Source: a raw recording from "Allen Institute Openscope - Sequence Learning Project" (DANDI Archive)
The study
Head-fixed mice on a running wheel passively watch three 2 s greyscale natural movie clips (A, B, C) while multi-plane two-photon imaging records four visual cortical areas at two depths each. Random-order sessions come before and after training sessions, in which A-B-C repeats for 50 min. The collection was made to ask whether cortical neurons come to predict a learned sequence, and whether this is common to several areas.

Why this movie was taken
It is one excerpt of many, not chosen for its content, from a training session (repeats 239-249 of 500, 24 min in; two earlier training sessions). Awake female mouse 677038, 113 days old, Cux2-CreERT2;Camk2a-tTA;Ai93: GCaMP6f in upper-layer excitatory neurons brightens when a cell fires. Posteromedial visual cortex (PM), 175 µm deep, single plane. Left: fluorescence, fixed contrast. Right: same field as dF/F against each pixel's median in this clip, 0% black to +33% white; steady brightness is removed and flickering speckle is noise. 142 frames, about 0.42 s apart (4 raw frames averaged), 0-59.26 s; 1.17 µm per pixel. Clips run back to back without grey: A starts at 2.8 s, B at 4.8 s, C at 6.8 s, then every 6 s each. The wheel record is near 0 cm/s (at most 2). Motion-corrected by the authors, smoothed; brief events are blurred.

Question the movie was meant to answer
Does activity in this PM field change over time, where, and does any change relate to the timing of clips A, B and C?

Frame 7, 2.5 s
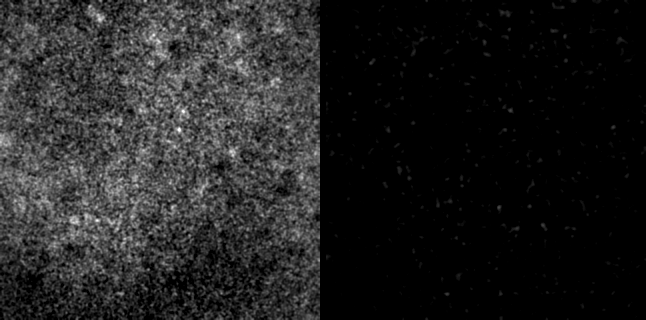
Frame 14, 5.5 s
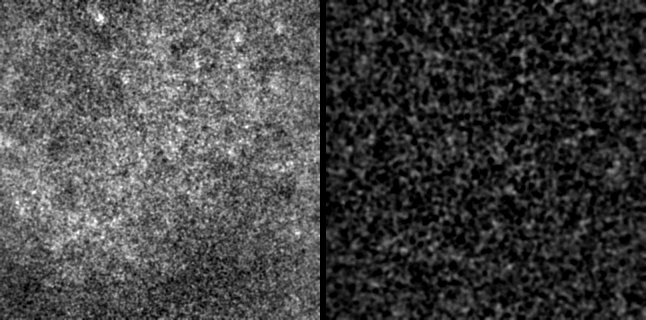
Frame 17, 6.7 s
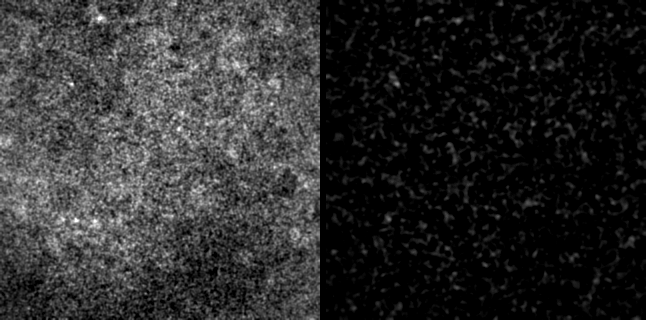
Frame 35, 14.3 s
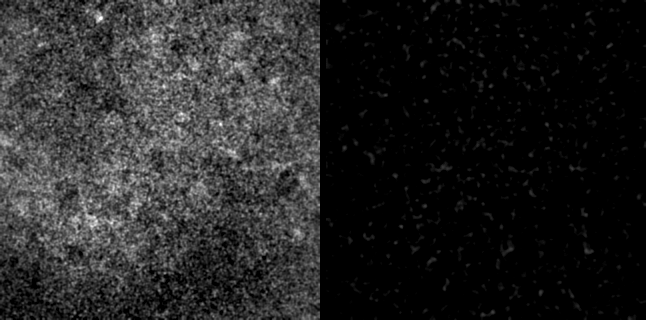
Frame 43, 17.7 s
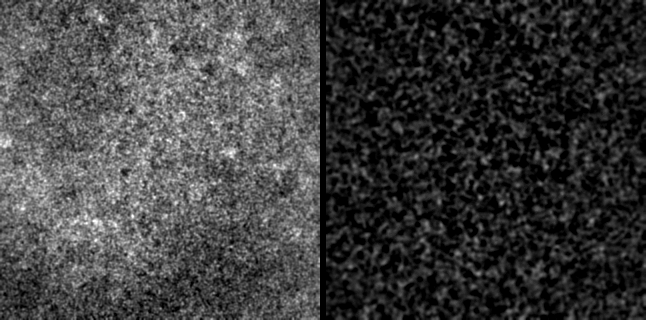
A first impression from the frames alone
One cell fires at the end of B, so it may report the offset or end of a clip rather than the start of C. Seen: the same soma-sized site brightens at 0.8, 24.8, 42.9 and 48.8-49.2 s, each time within one frame of the B-to-C change, and skips most other cycles. The earlier summary reports that probably the same cell fired after four of five B clips in random order, when grey or A followed. Inference: C pixels are not required. Late B content with a delay, a B-offset response or a learned expectation of C all remain possible. The cell is interesting because its drive appears tied to what has just ended, and because the random-order session followed training, so an expectation could have survived there.

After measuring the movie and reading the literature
A cell tuned to the end of clip B
One small spot in a mouse's visual cortex brightened after all 4 fully recorded endings of movie clip B in a random-order test, whatever came next; learning the sequence need not be the cause, since some cells in an untrained mouse do the same.

A spot about 9 µm wide in layer 2/3 of area PM brightens as clip B gives way to C. All four listed events pass 3 MAD after surround subtraction and no other frames do. The remaining cycles are mostly weak rather than silent: the median z at the change is 3.0 over ten cycles, and later phases are near zero. By a matched filter, 6 of 10 B endings pass.

The decisive test is the random-order movie of the same mouse three days later. The fields register well (0.90 overall, 0.91 locally). At the predicted position the site fires after 4 of 4 fully recorded B endings, followed by grey twice, A once and C once, and in no other frame. Only 2 of 1,000 random positions did so. C that follows something else gives nothing. So C pixels are not required, and a response to any clip ending is out. This holds for one site in two one-minute excerpts; the fifth B ending was cut short and showed no response in the time available.

Whether an expectation was learned could not be tested in this cell, because the field from its first training session matches poorly (0.61). The nearest spot there was not B-end locked; if it were the same cell, that would speak for change. What can be said is that training is not needed for such cells to exist. In an untrained PM mouse in random order, 12 of 95 sites were B-end locked against 1.3 expected from shuffled labels, and 4 responded at every B ending against 0.01 expected. One untrained mouse and four B endings support this, and that mouse was running in part. This mouse's first training session had 5 of 64 such sites, but in fixed order B's end and C's start coincide.

The cause remains open between late-B content and B's disappearance. Only 3 of the 12 untrained-mouse sites were clearly active well before B ended. For the target, 0.42 s averaging cannot separate B's last 0.1-0.2 s from the cut, given a PM latency of about 91 ms (PMC10619982). Eye movements were not available. Averaging and excerpting limit timing and counts but would not create a local spot at the same anatomical place in two sessions.

Segment-tuned firing in AM-PM is established (PMC10619982), as are sparse, gain-variable episodes in V1 (PMC8397750). Learned activity at an omitted element in V1 (PMC10849505) is the alternative, not required here. The record reports no such result and no source paper was found. The value is mainly a caution: in fixed order, a cell driven by B's end can look as if it responds to, or expects, C.

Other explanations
1. B-specific offset: not excluded, about 32%. For: the target peaks across the cut, grey followers gave the two largest peaks (n=2), and 9 of 12 untrained-mouse sites are not clearly active early. Against: 3 of 12 are.
2. Late-B content with latency: about 48%. For: the 3 of 12 and ordinary movie-segment tuning. Against: no image test.
3. Generic clip offset: under 2%; no event after A or C, even when grey follows.
4. C onset: under 1%; 0 responses to 7 C onsets not preceded by B, and 3 of 4 events occur without C.
5. Learned expectation of C: about 7%. The target was securely seen only after training, so a contribution is not excluded. Against: similar sites exist without training. That shows learning is not necessary for the class, not that it is absent in this cell.
6. B-linked eye movement or arousal: about 8%; no eye data. Running is near 0 in both target movies, but 0-21 cm/s in the untrained mouse and 42-61 cm/s in the first training session.
7. Artefact: under 2%.

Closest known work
Nearest: PMC10619982 (opened, passages): about 97% of V1 and AM-PM units are movie-tuned, firing in particular segments, some under 100 ms; AM-PM latency 91 ms; selectivity largely survives scrambling in visual areas. Same: brief segment-tuned firing in PM without need of sequence. Differs: electrophysiology, another movie, no A-B-C training. What is left as new is only this example: one site that keeps its B-end timing in fixed and random order.
PMC8397750 (opened, passages): V1 L2/3 sparse episodes at fixed movie times with gain varying across weeks. Differs: V1, GCaMP6s, one movie.
PMC10849505 (opened, passages): trained image sequences in V1 L2/3, raised activity at an omitted element; 1 of 107 B-responsive cells fired exclusively then. The learned alternative; other area and stimuli.
PMC7018721 (search abstract only): sparse V1 coding of natural images.

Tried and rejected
Site match to the first training session: only 0.61, and the spot nearest the mapped position, (81,93), fires at varied phases. If that is the same cell, it was not B-end locked on day 102, which would favour change with time or learning; identity is too unsafe to decide.
First count of naive sites (12 for B against 1-2 for others) was unfair because B had only 4 trials. With four-trial subsets, A, C and grey endings give means of 2.5, 2.7 and 3.1 and maxima of 6, 7 and 6. B still exceeds these, but the excess is smaller than first counted.
Against a general effect: the random movie of this mouse has 1 B-locked site of 20, not significant at the loose criterion (p = 0.056; 0.0053 at 75% hits); the main clip has 1 of 20; AM has 0 of 31; mean site activity shows no B-end peak in this mouse's main and random clips.
In the fixed-order movies (first training session, V1, AM) the end of B and start of C are the same moment, so those counts cannot tell them apart.
My earlier wording that many untrained-mouse sites rise before B ends is narrowed to 3 of 12.

